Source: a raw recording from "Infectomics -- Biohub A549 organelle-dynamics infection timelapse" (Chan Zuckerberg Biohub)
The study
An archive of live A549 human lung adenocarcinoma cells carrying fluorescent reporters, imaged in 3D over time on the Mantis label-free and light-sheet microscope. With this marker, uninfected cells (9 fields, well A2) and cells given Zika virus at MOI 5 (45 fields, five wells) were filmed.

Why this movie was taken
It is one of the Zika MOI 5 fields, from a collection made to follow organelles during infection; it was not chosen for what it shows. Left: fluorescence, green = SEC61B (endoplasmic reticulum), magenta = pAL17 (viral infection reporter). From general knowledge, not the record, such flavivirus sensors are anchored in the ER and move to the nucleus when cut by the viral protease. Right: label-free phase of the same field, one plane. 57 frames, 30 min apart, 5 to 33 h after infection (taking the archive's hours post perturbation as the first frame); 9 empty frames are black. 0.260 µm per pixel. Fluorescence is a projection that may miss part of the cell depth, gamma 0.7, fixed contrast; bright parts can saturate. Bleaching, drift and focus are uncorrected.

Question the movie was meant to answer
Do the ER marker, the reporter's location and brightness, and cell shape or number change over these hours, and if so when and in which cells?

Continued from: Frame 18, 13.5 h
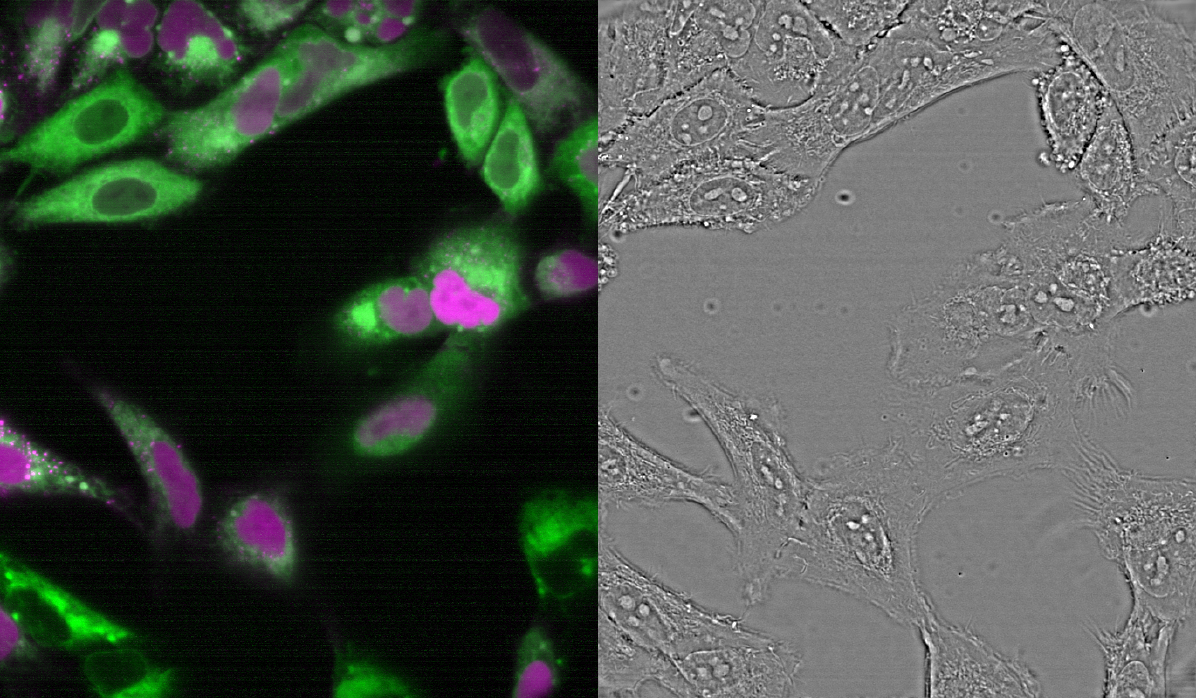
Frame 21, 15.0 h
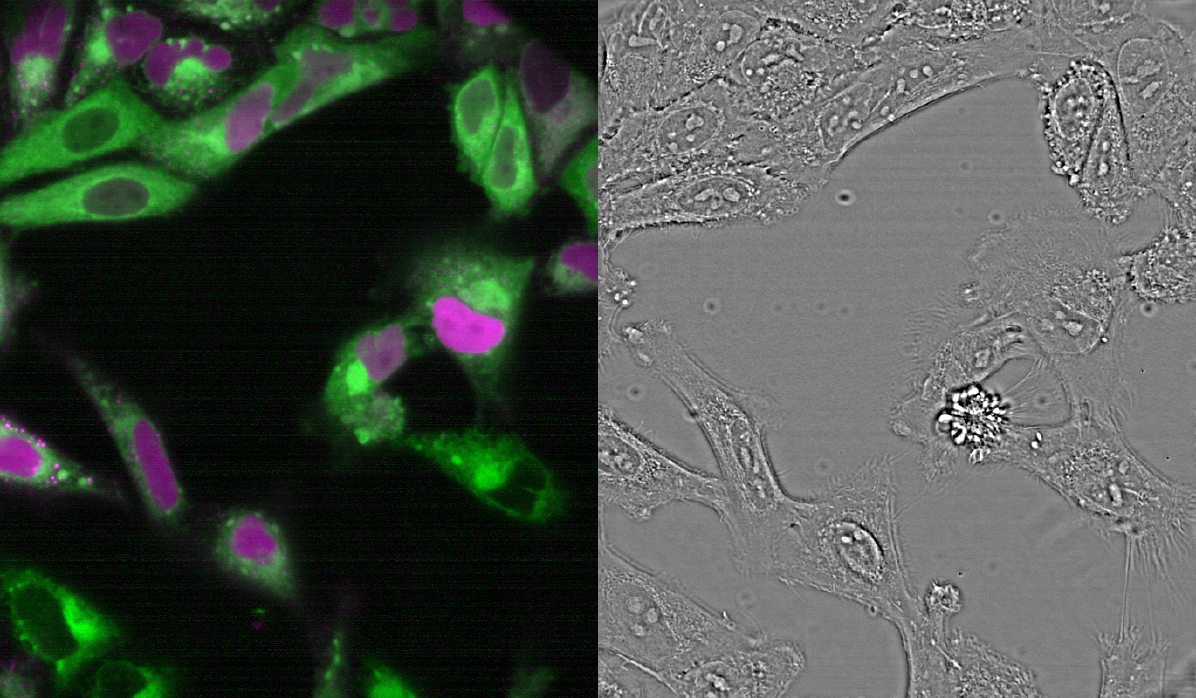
The cell below the pair dies abruptly, probably by apoptosis. It is still spread with an oval nucleus at 14.0 h, but by 14.5 h it is a ball of SEC61B-containing blebs around a small, angular pAL17-positive nuclear remnant. By 15.0 h it has shrunk further and no distinct nucleus remains, which argues against mitotic rounding. Actomyosin contraction probably drives the blebbing. Its nuclear pAL17 was only modest, so infection, stress or another trigger remains possible.

The paired cell survives; its nuclear pAL17 is still strong but slightly below its 13.5 h peak. Its lobed nucleus smooths into a bean by 15.0 h, while its ER gathers into a rounded mass nested in the concavity, so the lobing was partly transient but local ER pressure remains plausible. The neighbour keeps its ER mass as its nuclear cleft deepens again.

A SEC61B-bright, pAL17-poor cell crawls into the gap. It carries a juxtanuclear ER clump and SEC61B strands across its nucleus, probably envelope folds. This could be infection that the poorly expressed reporter cannot show.

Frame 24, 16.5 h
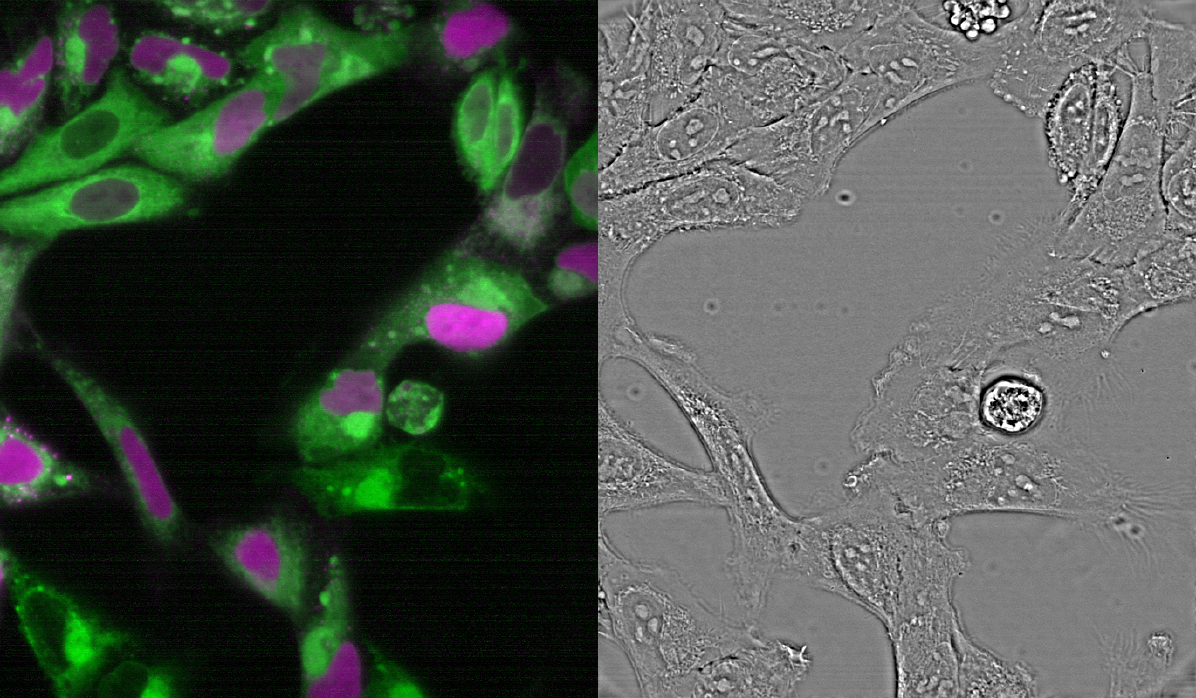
The dead cell moves into a late stage, while ER masses in several living cells persist. Its separate blebs at 15.5 h have become one smooth sphere by 16.0 h, which enlarges slightly by 16.5 h and still holds SEC61B-containing fragments. This is probably secondary necrosis, in which an apoptotic body swells as it loses ion control. A second cell is blebbing at the upper edge by 16.5 h, so death is no longer isolated, but its cause is unknown.

The paired cell stretches toward its neighbour, its ER mass loosens and its nuclear concavity flattens, while nuclear pAL17 stays strong. Cell tension therefore shapes this nucleus too. The neighbour instead condenses its ER into a tight ball. The pAL17-poor cell keeps its clump but loses the strands across its nucleus, which fits temporary folds.

Upper-left reporter-positive cells also show ER clumps with nuclei curved around them, whereas adjacent SEC61B-bright cells keep even ER and oval nuclei. This cell-to-cell difference favours infection proceeding unevenly, without proving it.

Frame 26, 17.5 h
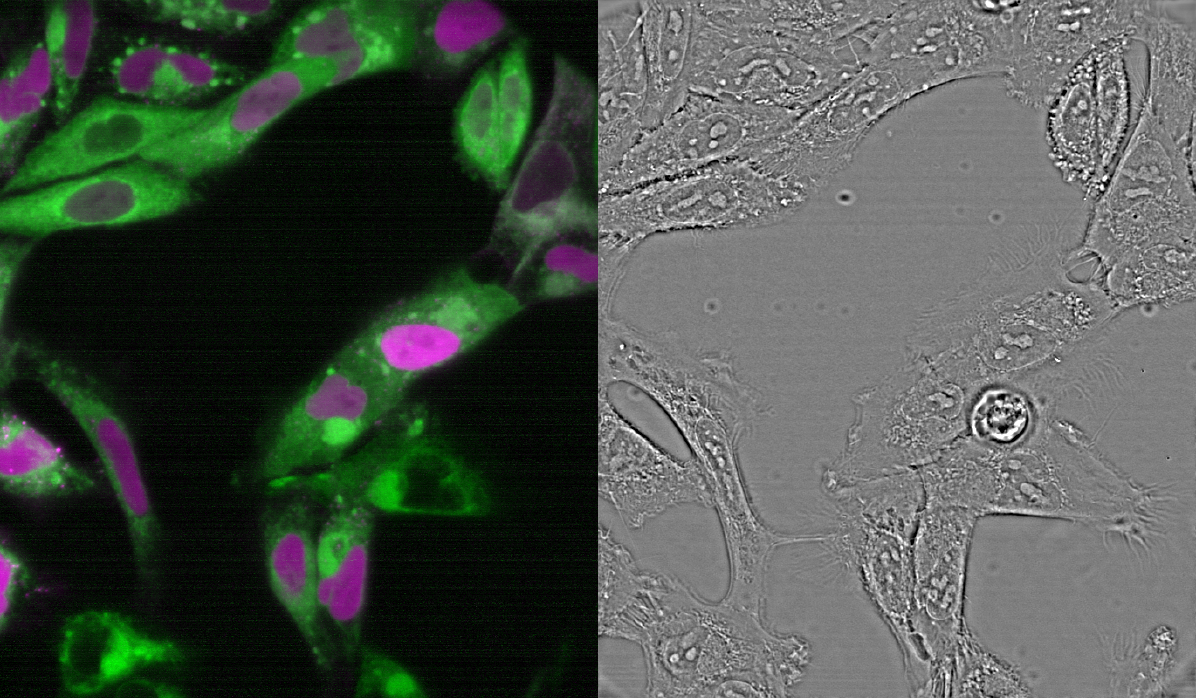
The dead cell is now losing its contents, completing what is probably secondary necrosis. Its sphere still holds SEC61B-bright fragments at 17.0 h, but by 17.5 h phase shows a clearer body and only small SEC61B clumps remain there. Membrane rupture and breakdown would fit, although the sphere may have partly left the fluorescence depth.

The infected-looking central cells stay attached and viable while they rearrange. The paired cell pulls away from its upper contact and settles against its neighbour; its nucleus becomes a smooth oval, still strongly pAL17-positive. The neighbour keeps its tight ER ball against a lobed nucleus, with no matching reporter rise. A reporter-positive cell that crawled in from the lower edge has joined the chain, side by side with the lower daughter of the earlier division. I call it the chain cell from here. It arrived with its ER already gathered into a ring-shaped mass beside its notched nucleus, probably remodelling in another cell.

A SEC61B-bright upper-left cell also develops a notched nucleus while its ER stays even, so the contrast I drew there at 16.5 h is weaker: nuclear shape alone does not mark infection.

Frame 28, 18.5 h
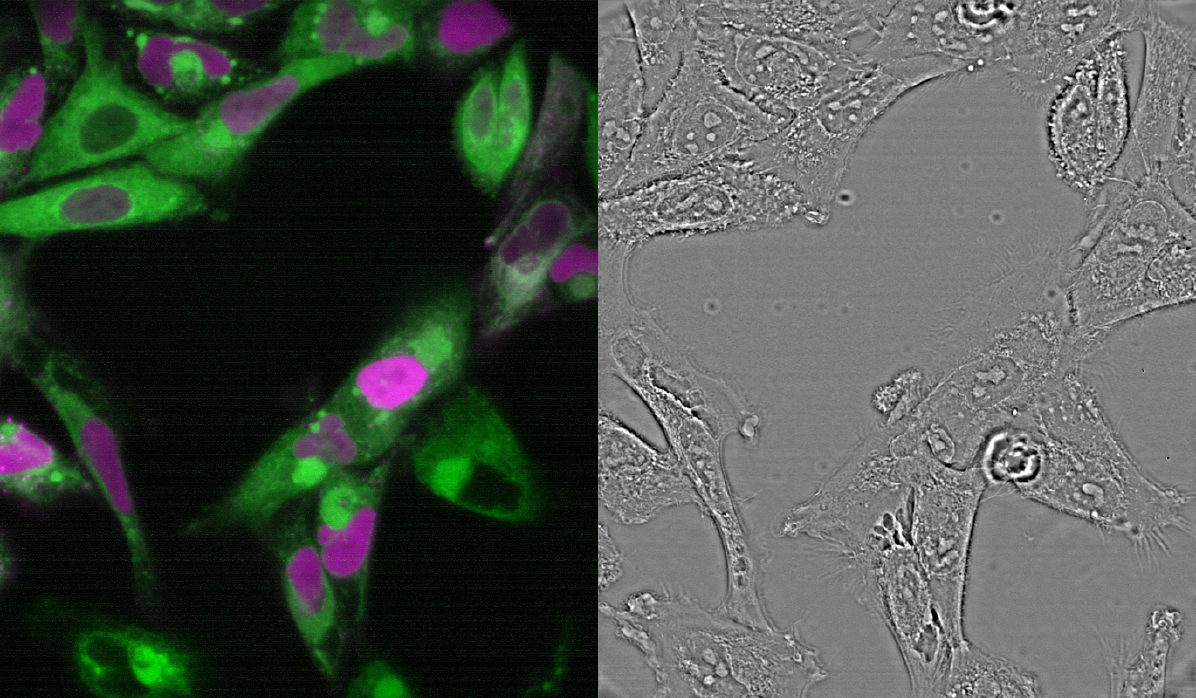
ER consolidation is spreading to more cells, and the nuclei beside the compact ER masses are being shaped with them. The upper-left reporter-positive cell now wraps its nucleus almost completely around its SEC61B clump. The central neighbour's nucleus splits progressively into lobes over its persistent ER ball, and the chain cell's ring fills toward a dense mass. At the upper right, a weakly pAL17-positive cell changes from an oval to an indented nucleus by 18.0 h, with ER gathered at the indentation. Zika replication membranes probably collect here: in other work, ER clusters grow, merge and converge beside the nucleus without needing microtubules or actin (PMC10754076). Cell tension could also fold these nuclei.

Reporter signal remains uneven: the paired cell's nucleus stays bright, while its neighbour's gains none. The pAL17-poor cell withdraws its ER-rich tail by 18.0 h, yet keeps its clump as its surrounding ER spreads again, so overall contraction explains that clump poorly. In contrast, the SEC61B-bright upper-left cell loses its nuclear notch while its ER stays even, suggesting a reversible shape change. The dead cell's sphere becomes irregular, consistent with continued breakdown.

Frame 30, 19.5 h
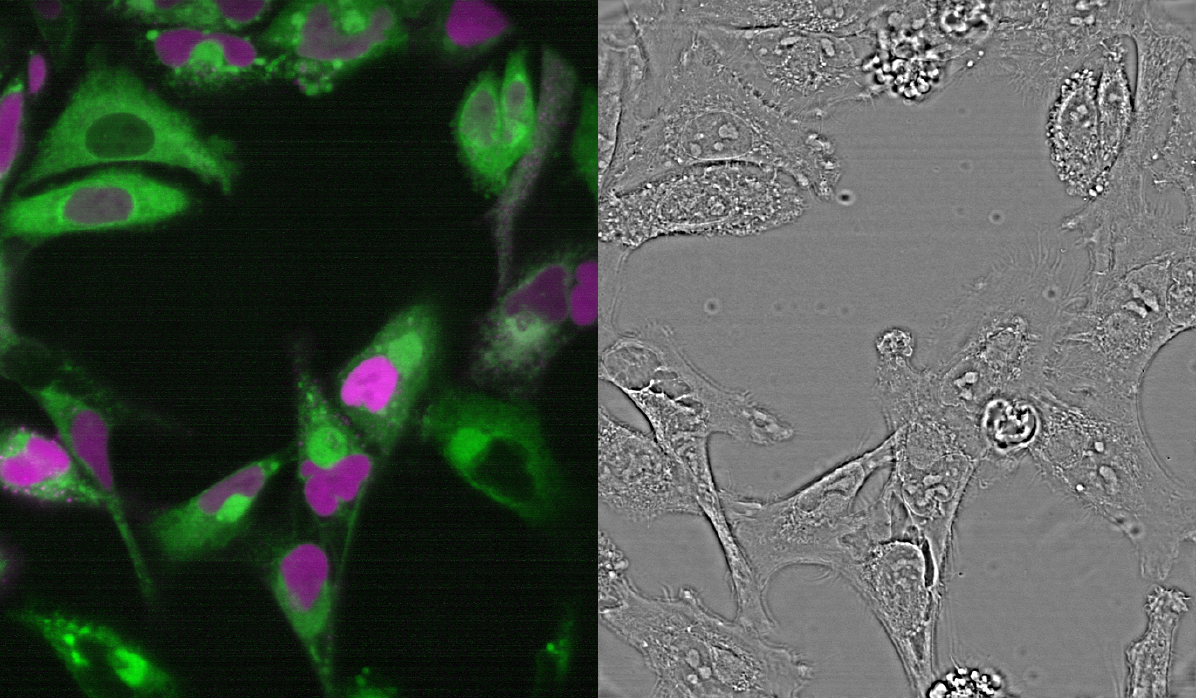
Cell death is now spreading beyond isolated cases, while ER masses outlast rapid changes in nuclear shape. A SEC61B-bright cell with modest nuclear pAL17, at the free edge of the upper-left group, is still spread at 18.5 h. By 19.0 h it has pulled up into a blebbing body, and by 19.5 h it is a dense cluster of blebs, probably apoptosis. A cell at the lower edge is also blebbing strongly by 19.5 h. Its fate is unclear, and neither case shows that virus was the cause.

The neighbour detaches from the paired cell by 19.0 h and its lobed nucleus becomes one elongated oval, although the ER ball stays against it. I therefore gave ER pressure too much credit at 18.5 h; tension from cell contacts probably contributed strongly. The chain cell shows the reverse, squeezing upward as its nucleus becomes more lobed beneath its compact ER. The paired cell shortens and its nucleus indents; its nuclear pAL17 has held a plateau since about 15 h, below the display limit, so no large new release is apparent there.

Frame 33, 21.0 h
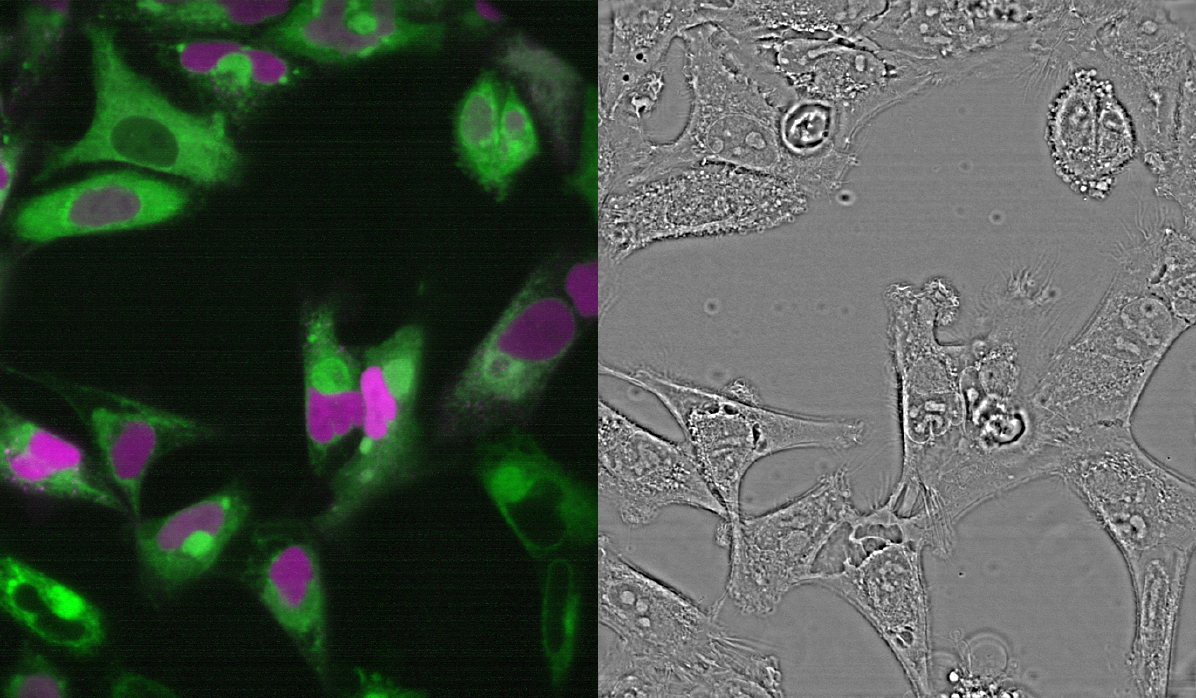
The ER masses persist while the cells around them move and reshape. The chain cell crawls up beside the paired cell and pulls in its tail, and its lobed nucleus becomes a blocky shape. The paired cell's nucleus rounds at 20.0 h, then narrows into a rod beside it, probably squeezed by contact or stretched by tension. The chain cell's ER mass stays round throughout. The neighbour spreads without losing its ER ball, and the weakly positive upper-right cell loses its nuclear notch yet keeps a rounded ER body. This favours a lasting ER change, probably viral remodelling, over a by-product of cell shape. pAL17 shows no clear new release in these cells.

A pAL17-poor cell at the lower left behaves the same way: it has kept a large juxtanuclear SEC61B clump and a bright nuclear rim since about 15 h, through several changes of shape, so the reporter may miss infection there.

The upper-left dying cell's blebs merge into one sphere by 21.0 h. The lower-edge cell balloons into clear blisters from 20.5 h, so it is dying too. Both probably passed from apoptosis into secondary necrosis.

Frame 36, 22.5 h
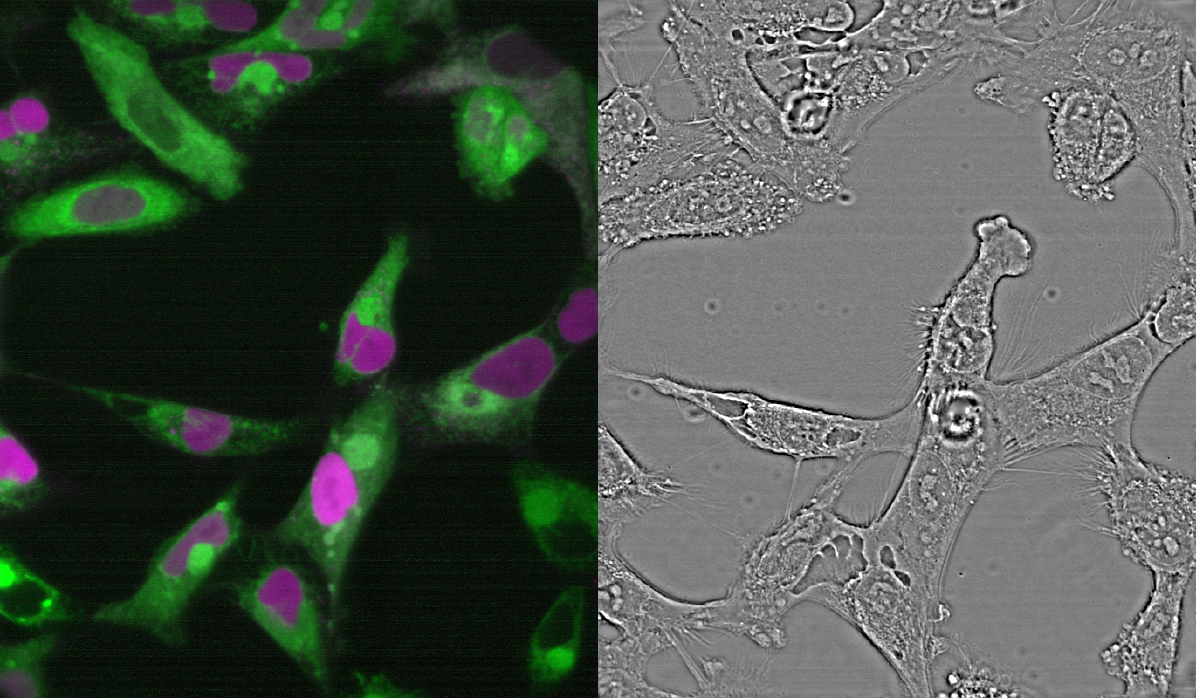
The ER masses travel with crawling cells, so in several cells they now behave as stable structures. The chain cell detaches from the paired cell and crawls into open space behind a ruffled front. Its ER mass rides between the front and the trailing nucleus, as a structure held beside the nucleus would. The nucleus folds more deeply, and by 22.5 h a fine SEC61B-lined cleft divides it, probably an infolding of the envelope. The paired cell slides the other way and stretches; its nucleus relaxes from rod to oval while its rounded ER bodies persist. The neighbour narrows, and its nucleus bends around its unchanged ER ball.

A pAL17-poor spindle cell at the lower right gathers a compact SEC61B clump from 21.5 h, possibly another infection the reporter misses. By contrast, the SEC61B-bright upper-left cell elongates sharply at 22.5 h yet keeps even ER, so elongation alone does not make clumps. No cell shows convincing new pAL17 release. The lower-edge dying cell has lost its clear blister by 21.5 h, consistent with rupture.

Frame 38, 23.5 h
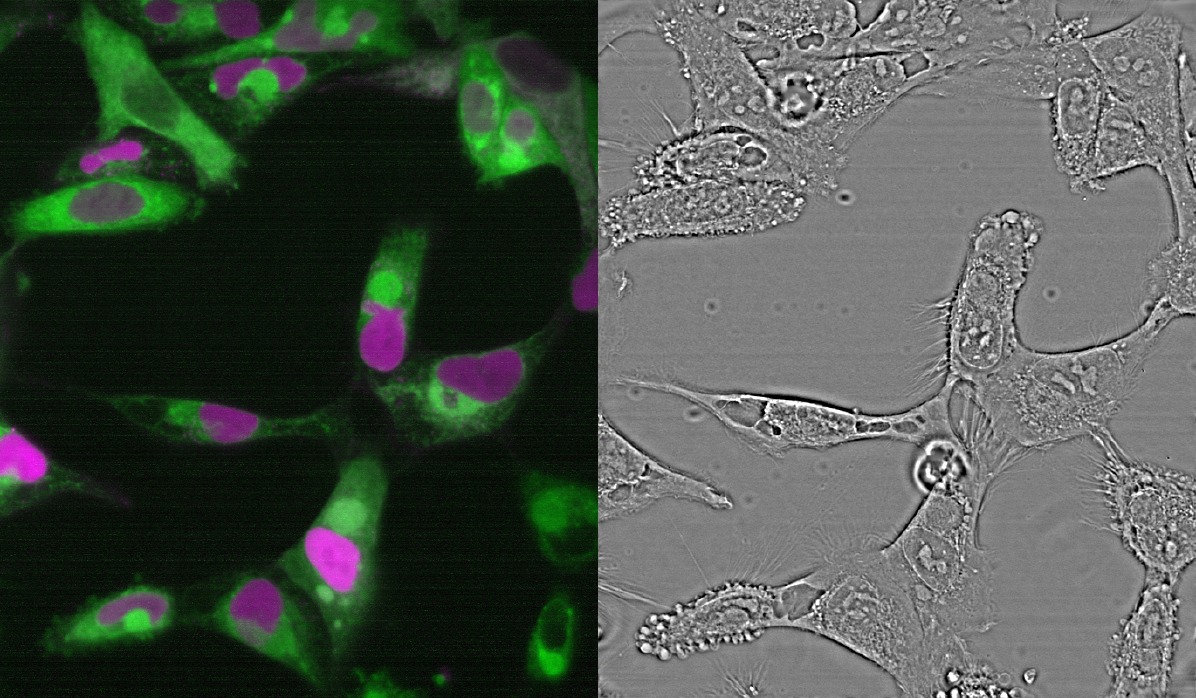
ER masses again outlast the nuclear shapes around them. The chain cell's nuclear cleft opens by 23.0 h and leaves an oval nucleus with a small lobe by 23.5 h, while its ER gathers into a rounder ball ahead of it. If that cleft was an envelope infolding, it was reversible. The cell's ruffled front also collapses into small blebs, suggesting it has paused its advance.

The neighbour pulls in its long tail and shortens, with beaded blebs along its edge by 23.5 h. Its nucleus curves more tightly around the unchanged ER ball, probably pressed against it by contraction; this may be retraction or early stress, as the nucleus remains intact. A strongly pAL17-positive upper-left cell squeezes between SEC61B-bright cells, and its nucleus becomes a barbell, probably through confinement.

The compact SEC61B-bright upper-right pair respreads with distinct nuclei, so it was not dying. Its ER is no longer even: one cell gathers bright SEC61B patches around its nucleus and the other a patch beside it, perhaps remodelling that starts later here. The pAL17-poor lower-left cell probably crawled out of view. No cell shows convincing new reporter release.

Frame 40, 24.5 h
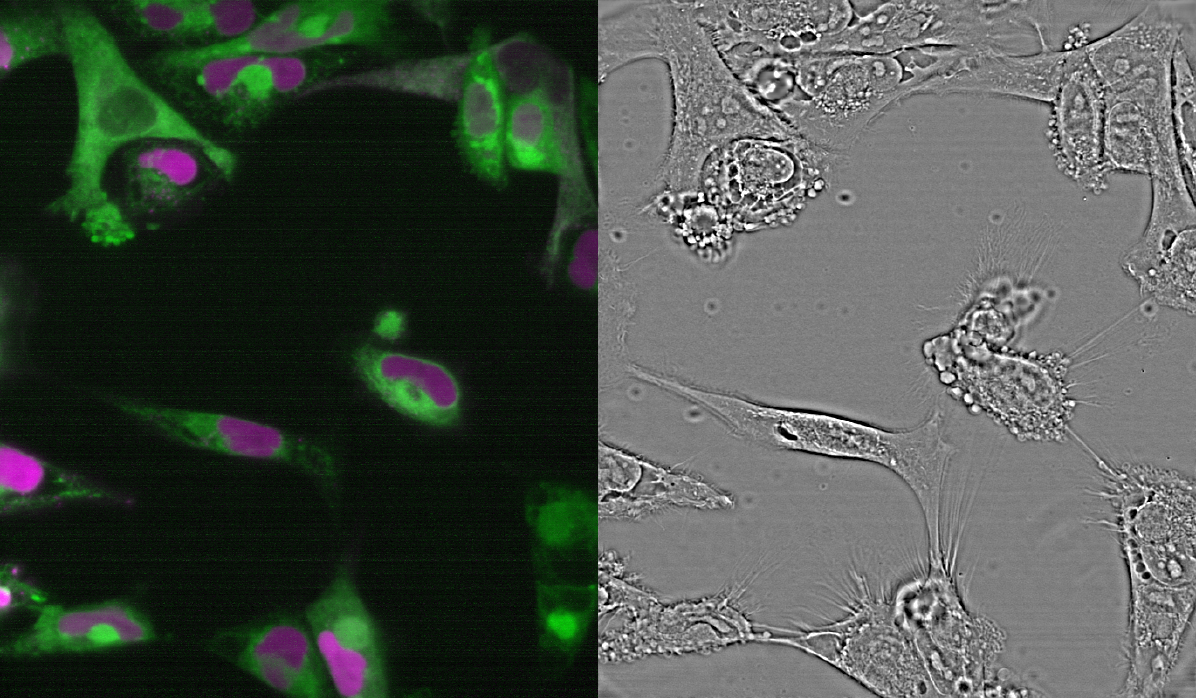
Two cells collapse abruptly between 24.0 and 24.5 h, and one is the chain cell whose ER mass I have followed for hours. At 24.0 h it is still spread, its blebbing front restored to a smooth lamella and its pAL17-filled nucleus intact. By 24.5 h only blebbed remains on retraction fibres are left, with a small SEC61B clump. Probably it died; its pAL17 has left the imaged depth, which fits a body that lifted off as it rounded, since phase shows blurred blebs above the focal plane. Virus-induced death is plausible here. However, the SEC61B-bright upper-left cell, which had even ER and an oval nucleus, also shrinks to a blebbing cluster, so a visible ER mass is not required for death.

The cell beside the chain cell contracts and blebs around a curved, intact nucleus, perhaps from lost attachment or stress. The upper-left cell with the barbell nucleus regains a compact nucleus but becomes vacuolated. The neighbour loses its beaded blebs and keeps its ER ball, so its earlier shortening was probably reversible retraction.

